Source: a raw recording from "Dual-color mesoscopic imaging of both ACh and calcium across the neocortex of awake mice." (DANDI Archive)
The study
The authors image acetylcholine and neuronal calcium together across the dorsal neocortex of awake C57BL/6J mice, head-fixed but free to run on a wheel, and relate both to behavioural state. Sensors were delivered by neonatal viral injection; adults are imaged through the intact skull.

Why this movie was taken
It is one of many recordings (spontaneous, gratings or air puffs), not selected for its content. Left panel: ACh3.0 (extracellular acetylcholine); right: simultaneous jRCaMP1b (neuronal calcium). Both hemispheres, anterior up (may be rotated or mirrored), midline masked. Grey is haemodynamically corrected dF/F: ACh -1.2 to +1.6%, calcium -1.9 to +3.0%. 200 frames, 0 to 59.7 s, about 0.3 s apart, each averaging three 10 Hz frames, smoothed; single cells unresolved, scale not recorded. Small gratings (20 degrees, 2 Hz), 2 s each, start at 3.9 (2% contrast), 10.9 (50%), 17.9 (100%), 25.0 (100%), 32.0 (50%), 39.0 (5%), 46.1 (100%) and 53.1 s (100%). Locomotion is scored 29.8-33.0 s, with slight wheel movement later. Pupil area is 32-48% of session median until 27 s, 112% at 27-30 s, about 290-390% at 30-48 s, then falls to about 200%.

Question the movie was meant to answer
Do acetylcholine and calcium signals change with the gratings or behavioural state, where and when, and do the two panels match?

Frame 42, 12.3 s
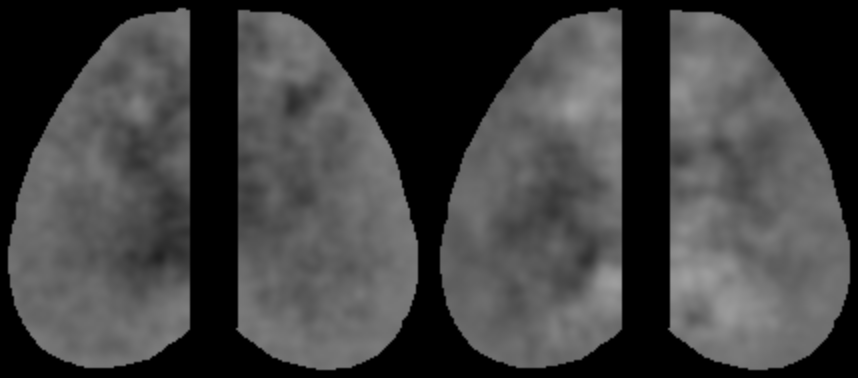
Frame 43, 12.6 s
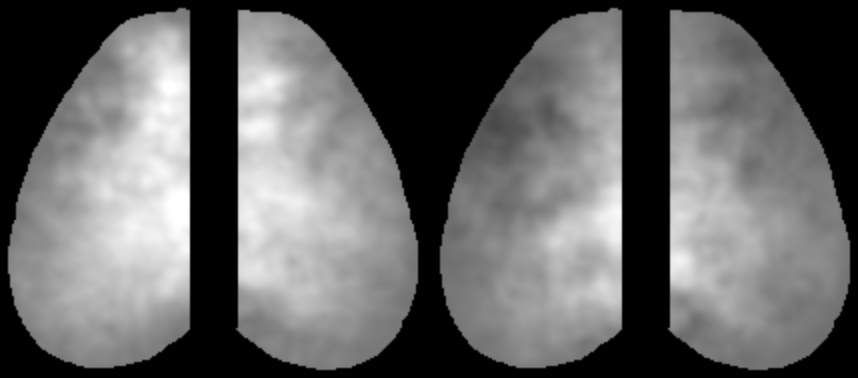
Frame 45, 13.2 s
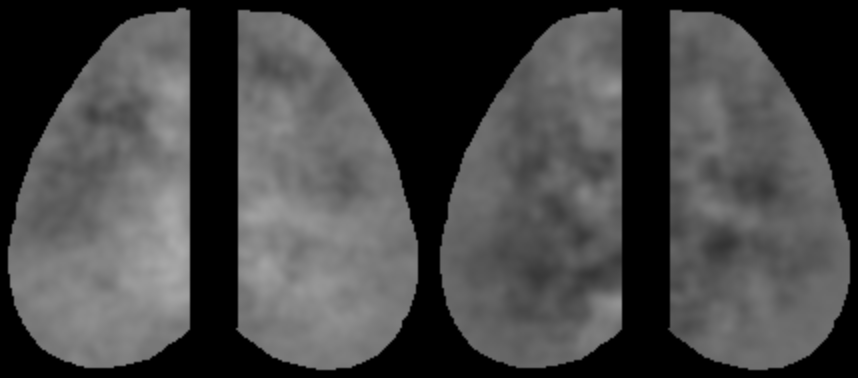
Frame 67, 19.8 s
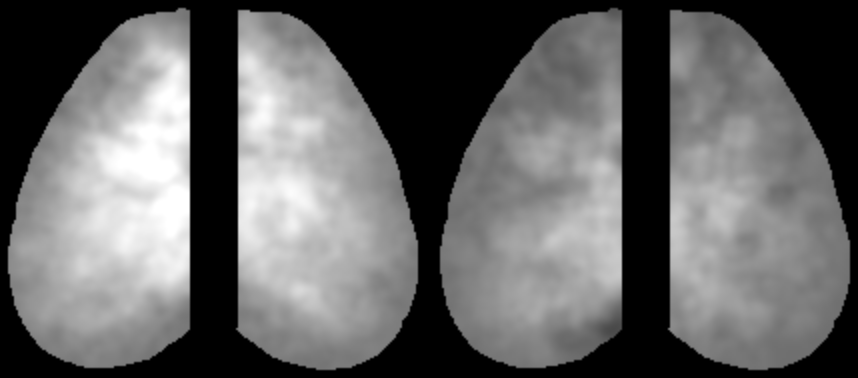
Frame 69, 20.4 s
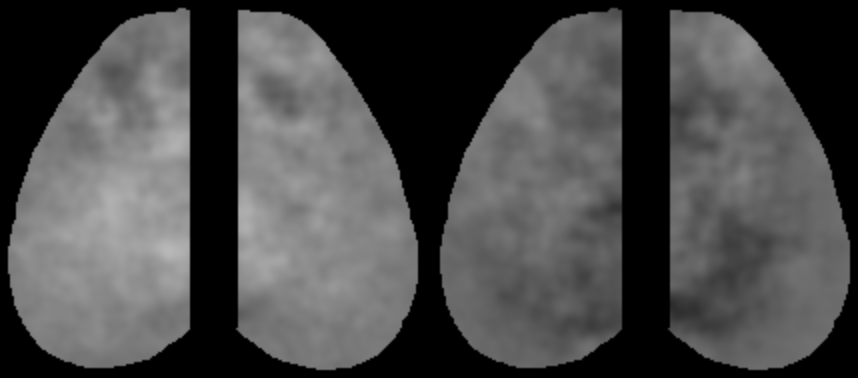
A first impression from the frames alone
Three successive high-contrast gratings are each followed by an acetylcholine rise at nearly the same delay, about 1.7-2 s after onset. Seen in frames: with gratings starting at 10.9, 17.9 and 25.0 s, acetylcholine rises by 12.6 s, 19.8 s and 26.7-27.0 s, so lags are about 1.7, 1.9 and 1.7-2.0 s. The notes judged each event alone and the summary called 19.8 s a possible coincidence; the shared lag was not considered. Inference: in a drowsy mouse a visible stimulus may trigger a late orienting or arousal response through the basal forebrain, with the third one tipping the animal into full arousal. A self-paced rhythm of about 7 s that happens to match the stimulus interval would look the same. Against it: a similar surge at 7.5 s comes 1.6 s after the 2% grating ended, and after 27 s the lags become irregular (34.5, 49.2 and 55.5 s are 2.5, 3.1 and 2.4 s after onsets). Three events chosen after the fact are weak evidence.

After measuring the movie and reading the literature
Acetylcholine surges after gratings are probably coincidence
In one movie of a mouse with very small pupils, acetylcholine rose about 2 seconds after three striped visual stimuli in a row, but similar surges also came at other times and none of ten comparable stimuli in three other movies gave the same steep rise, so chance alignment is the likeliest reading.

What could not be tested comes first. No other movie opened has a pupil this small, and face video and the raw 395 nm channel were not available. A response confined to that state is therefore not excluded.

The mouse spends the first 27 s with a very small pupil and no running, then becomes aroused. Meanwhile acetylcholine jumps in brief, cortex-wide surges. The first reader noticed that three consecutive gratings (50, 100, 100% contrast) were each followed by a rise at about the same delay.

The rises are there, 3 of 3, with peaks at 1.7, 1.9 and 2.3 s. Only two are alike: their maps correlate at 0.96. The third is a sustained step at the start of arousal (map r = 0.71-0.75), preceded by a jump about 0.8 s after that grating began whose map does match the earlier surges.

Surges with matching maps also come at 5.1, 7.5 and 52.5 s, at other lags. Of 10 strict peaks in the minute, 6 fall outside 1.5-2.4 s after an onset. Every one of six movies shows such peaks, including two air-puff movies without gratings. With events this common, shuffling the movie's own intervals gives a shared lag with probability 0.07-0.13.

Evidence against my reading must be stated. In this movie 4 of 6 high-contrast gratings are followed at 1.2-2.1 s by one of its steepest medial rises, against 0 of 2 low-contrast gratings (p = 0.015). The aligned mean of the chosen three gives p = 0.012, or 0.07 allowing any lag. The window was picked from the same data, and the fourth hit comes at a large pupil, which does not fit a drowsy-only response.

The delay does not repeat. In three other grating movies, steep rises follow 0 of 10 gratings of 50% or more, peaks follow 3 of 12 of 20% or more, as base rate predicts, and the aligned mean is flat (p = 0.70). That test had 77% power for a surge after half of the gratings. Air puffs raise ACh within a frame or two (2 of 2), so real responses are visible.

Frame averaging cannot make these surges, but choosing three events from one minute can make the pattern. Coincidence between ongoing cholinergic transients and the stimulus train is the best reading (about 75%). That facial movements drive the transients is inferred from the literature (PMC13251989, PMC10238096), not shown. The nearest opened paper, PMC13251989, reports weak early ACh responses to full-contrast gratings and non-specific signals at later times; PMC11281783 finds no grating response in cholinergic axons. The source paper could not be opened, and the record does not mention the effect.

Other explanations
1. Late arousal or orienting response to visible gratings (the interpretation offered), about 17%. For: 4/6 high-contrast gratings against 0/2 low-contrast in this movie, p = 0.015; the third is followed by pupil dilation. Against: 0/10 elsewhere; 6 of 10 strict peaks have other lags; earlier jump on trial 3; 53.1 s occurs at large pupil, so small pupil is not required; no surge at that lag after 32.0 and 46.1 s. Air puffs raise ACh within about 0.1-0.4 s (2 of 2 movies), but a puff is a stronger stimulus and one puff began with running.

2. Response to grating offset (2.0 s), about 3%. The chosen peaks lie -0.3, -0.1 and +0.3 s from offset. Two of three precede offset, and other movies do not repeat it.

3. Self-paced rhythm near 7 s, about 2%. Spacings 7.2 and 7.5 s fit, but the peaks at 7.5 and 17.1 s do not, and autocorrelation at 6.9-7.5 s is 0.05-0.10.

4. Motion or haemodynamic residue as the whole cause, about 3%. For: calcium jumps in the same frames at 12.6 and 19.8 s. Against: the 52.5 s ACh surge (medial 1.2%) has little calcium, and maps are smooth and bilateral. The 395 nm channel was not available.

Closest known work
Nearest: PMC13251989 (Chambers et al., preprint; opened in part). Same: ACh sensor in awake head-fixed mouse cortex, 2 s, 2 Hz drifting gratings at three contrasts. Spontaneous ACh fluctuates at 0.1-1 Hz, mostly with brief facial twitches. Full-contrast gratings evoke weak ACh within 0-1 s, without significant pupil or facial response. Later responses were left out because GFP controls showed non-specific signals at longer latencies, a warning for a 1.7 s lag. Differs: fibre photometry; not selected for small pupil. Left as new: nothing established; only an untested possibility at very small pupil.

PMC11281783 (opened passages). Cholinergic axons in visual cortex respond to locomotion, with no evidence of response to full-field gratings. Differs: axon calcium, full-field stimuli.

PMC10238096 (opened passages). Cholinergic axons across dorsal cortex rise with whisker movements and walking; brief twitches are frequent at rest, a ready source for such surges. Differs: spontaneous, axons.

PMC5105162 (opened passages). Cholinergic axon activity follows pupil and locomotion. No grating test in the passages read.

PMC8654357 (not opened; abstract). Weak basal forebrain cholinergic responses to visual stimuli.

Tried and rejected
- Aligned averages by contrast and movie with circularly shifted onsets: nothing at 1.5-2.1 s outside the chosen trials.
- First shared-lag test (+/-0.4 s) did not count the three as shared, because the third peaks at 2.3 s; the same test gave null probabilities of 0.001-0.041 for any train passing it, irrelevant because the data did not pass. Repeated with 0.6 s spread.
- Loose peaks scale with each trace's SD and include small ones. Repeated with prominence of 2 SD; conclusions unchanged.
- Steepest medial rises, no peak detector: in favour within this movie (4/6), against in the others (0/10).
- Visual-cortex calcium as proof that the grating was seen: weak, +0.8 to +2.1 null SD on the left until 46.1 s, then -0.5, and mostly negative on the right. Not usable.
- Averaging and excerpting: three 10 Hz frames per frame limits lags to about 0.3 s and cannot create surges of 0.6-1 s. The 2 px smoothing and 2x enlargement can make maps look alike, so map correlations are descriptive. The one-minute excerpt is the main risk: it supplies three events from a much longer session (20,599 frames). Display clipping affects deep troughs (for example 24-25.5 s), so the 25.8 s jump may be underestimated.

